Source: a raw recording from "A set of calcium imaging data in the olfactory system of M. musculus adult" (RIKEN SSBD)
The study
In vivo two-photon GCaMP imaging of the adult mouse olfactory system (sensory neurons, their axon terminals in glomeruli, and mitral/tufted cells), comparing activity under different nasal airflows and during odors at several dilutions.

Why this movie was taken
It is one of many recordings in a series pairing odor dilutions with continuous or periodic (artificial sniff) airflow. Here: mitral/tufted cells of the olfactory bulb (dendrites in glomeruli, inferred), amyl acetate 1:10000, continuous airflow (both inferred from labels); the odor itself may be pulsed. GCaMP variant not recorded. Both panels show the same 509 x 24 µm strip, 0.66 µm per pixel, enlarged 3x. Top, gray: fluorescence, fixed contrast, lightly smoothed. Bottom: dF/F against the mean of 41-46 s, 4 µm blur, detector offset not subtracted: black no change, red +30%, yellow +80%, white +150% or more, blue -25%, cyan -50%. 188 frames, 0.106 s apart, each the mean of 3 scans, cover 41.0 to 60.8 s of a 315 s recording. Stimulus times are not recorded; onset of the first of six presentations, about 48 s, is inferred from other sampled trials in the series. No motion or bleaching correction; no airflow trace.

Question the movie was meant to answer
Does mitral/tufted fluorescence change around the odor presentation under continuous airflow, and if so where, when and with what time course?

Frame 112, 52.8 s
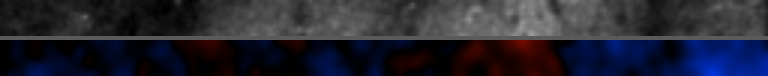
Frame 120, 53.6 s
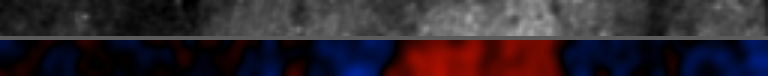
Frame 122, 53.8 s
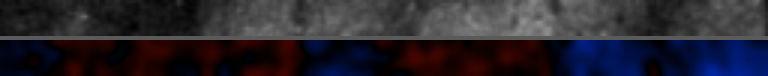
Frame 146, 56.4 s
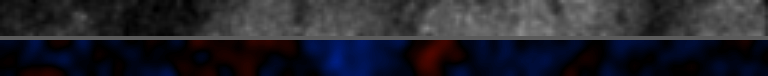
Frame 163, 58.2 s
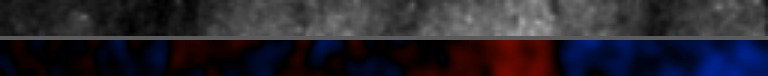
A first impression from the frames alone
The two strongest odor responders stay mostly below their own baseline for 10 s, roughly in order of response strength. Seen: after about 51 s the far-end tufts average about -6% (dips to about -15%) and the middle tufts about -4%, with brief returns to baseline. The weaker inner part and the non-responding outer and dim-side tufts keep bursting around their old level. Inference: something left by strong activation (lingering periglomerular inhibition, afterhyperpolarization, adapted receptor input) lowers tonic calcium or burst probability. The return-and-dip pattern looks more like missing bursts or pauses than one smooth recovery, but bursts in the baseline mean explain only a percent or so. Local focus change, bleaching of the brightest tissue and a single trial are the main weaknesses.

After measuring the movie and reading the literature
Strongest odor-responding glomeruli stay below rest for seconds
After about one second of strong odor response, the two most strongly activated patches of output-neuron dendrites in one mouse olfactory bulb strip stayed below their own resting signal for the remaining 9-10 seconds filmed, in both of the two recordings examined; the cause was not tested.

What could not be tested comes first: no blanks, no other presentations, no receptor-axon or reference channel. The cause is therefore untested, and a slow non-neural signal is not fully excluded.

Mitral and tufted cell tufts carry ongoing calcium signals, so they can fall below rest. The claim was that the strongest amyl acetate responders do so for ten seconds. In both strong tufts and both movies, 4 of 4 tuft-presentations, they do. Under continuous airflow far-end averages -6.1% and middle -4.5% after 51.2 s; under periodic airflow, -12.8% and -8.1%. Bins responding 60% or more fell by over 2% in 15 of 15, bins under 15% in 0 of 16. The dip outlasts the excerpt, so 9-10 s is a lower limit. It is one strip.

The order claim is narrower than stated. Intermediate bins dip in 2 of 9 and 7 of 8 cases; a 52% hot spot shows no dip under continuous flow; the five-tuft rank order is broken once in each movie. Strong against weak is secure; fine grading is not.

The first reader's 'missing bursts' is not the main account: all quantiles fall together. Under periodic flow far-end sniff modulation about halves for roughly 5 s, while middle loses modulation at most briefly and outer keeps about 25%. Gain loss is thus clear in one of two strong tufts, and indicator nonlinearity could contribute.

Lateral drift is at most 0.06 um. Bleaching would have affected equally bright tufts, and far-end recovers under periodic flow. Frame averaging and blur cannot create a 10 s local dip. Baseline choice can change its size: far-end was already -2.2% before the odor, and rebaselining leaves -3.9% and -10.6%. Extrapolated drift could explain the continuous far-end dip alone but not its plateau or repeat. Blood volume and focus in depth remain possible.

I favor a real, local, activity-dependent calcium depression (0.8), with reduced sensory input the leading but untested cause (0.4). Afterhyperpolarization, calcium-extrusion or indicator undershoot and periglomerular inhibition remain rivals.

The source paper was not available, so whether it shows this is unknown. The nearest opened paper, PMC8059884, links suppressed tuft calcium to reduced glutamate but scores only to 0.5 s after the odor; PMC4585128 shows adaptation of later responses. What is left as new is the seconds-long after-dip in strong responders. I call it a new case of known adaptation, with Patterson 2013 an unread lead.

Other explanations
None of 1-3 was tested directly.
(1) Intrinsic M/T afterhyperpolarization, calcium-extrusion or indicator undershoot, 0.2. For: uniform quantile shift; middle tuft recovers its sniff modulation while its mean stays low. Against: long for such effects (established knowledge); sustained far-end modulation loss.
(2) Lingering periglomerular inhibition of M/T dendrites, 0.15. For: local. Against: no direct evidence.
(3) Lateral inhibition, 0.05. Outer, between responders, falls during the periodic odor (-18%) and then returns (+0.3%).
(4) Blood-volume absorption or a local pure z shift, 0.12; one channel cannot exclude these. Against: onset within 1-2 s and a change in sniff modulation; dark gaps beside the tufts barely fall (-0.9 to +0.1% continuous, -1.7 and -0.5% periodic), a weak test because they are dim and offset is not subtracted. Lateral shift at most 0.06 um, structure correlation 0.94-0.99.
(5) Bleaching, 0.03. Inner and outer are as bright at rest and lack a comparable fall; periodic far-end recovers at +0.58%/s (0.35 to 0.82).
(6) High baseline or slow drift, partial contributor: far-end was already -2.2% at 46-48.4 s in both movies; rebaselining leaves -3.9% and -10.6%.
Probabilities are judgments; 1-3 with reduced sensory input (0.4) form the 0.8 for a real calcium effect.

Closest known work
Nearest opened: PMC8059884 (passages): dual glutamate/calcium imaging of M/T tufts; calcium suppression often occurs with glutamate below baseline, possibly from receptor-neuron adaptation. Same: tuft calcium below baseline. Differs: suppression scored only to 0.5 s after odor offset. Left as new: the 9-10 s after-dip in strong excitatory responders.
PMC4585128 (opened): a 30 s odor weakens later M/T glomerular responses for minutes, attributed to peripheral adaptation. Differs: test responses, not resting level.
PMC13116878 (opened): resting glomerular calcium depends on airflow and receptor-neuron firing. Differs: no post-odor dip in passages read.
PMC6597857 (opened): sniff-linked M/T suppression. Differs: phasic.
PMC3610170 (opened): habituating M/T glomerular responses; no undershoot in passages read.
PMC3578271 (opened): OFF and inhibited juxtaglomerular cells.
PMC6175855, PMC8127944, PMC7335155, PMC6397952, PMC5179112 (opened by keyword): no matching result in passages returned. PMC8275716 and PMC4219419: keyword search returned nothing.
Not opened: PMC4463813 (mitral afterhyperpolarization). Lecoq 2009, PMC6666444, unavailable. Patterson 2013, seen only as a citation; remembered as an M/T odor 'afterimage', an untested lead that could lower novelty.

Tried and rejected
Processing: each frame averages 3 scans (0.106 s), with 4 um blur and a fixed per-pixel baseline. None can make a 10 s tuft-specific dip; blur could spread it at tuft edges. Undeducted detector offset shrinks dF/F, especially in dim tissue, so sizes are not comparable across brightness and dim-side or gap nulls are weak. The gray panel shows the same dip (-11.7%, -8.4%) but is the same data, not independent evidence. The excerpt (19.8 s of 315 s) hides the end of the dip and five other presentations, and makes the 41-46 s baseline matter; rebaselining keeps the dip. No repeated frames and no low-end clipping.
Drift: the 41-48.4 s far-end slope (-0.42%/s) would extrapolate to nearly the whole continuous dip (residual -0.6%). From 42 s it is -0.10 (-0.72 to +0.51), an interval too wide to reject drift alone; the post-odor plateau and the periodic repeat (residual -8.8%) do so. The same extrapolation gives a residual of -6.4% in the non-responding outer tuft, so it is unreliable. For the periodic middle the residual is -3.0%.
Sign control: the same measure detects real periodic-odor suppression in outer (-18%) and dim-side (-14%).

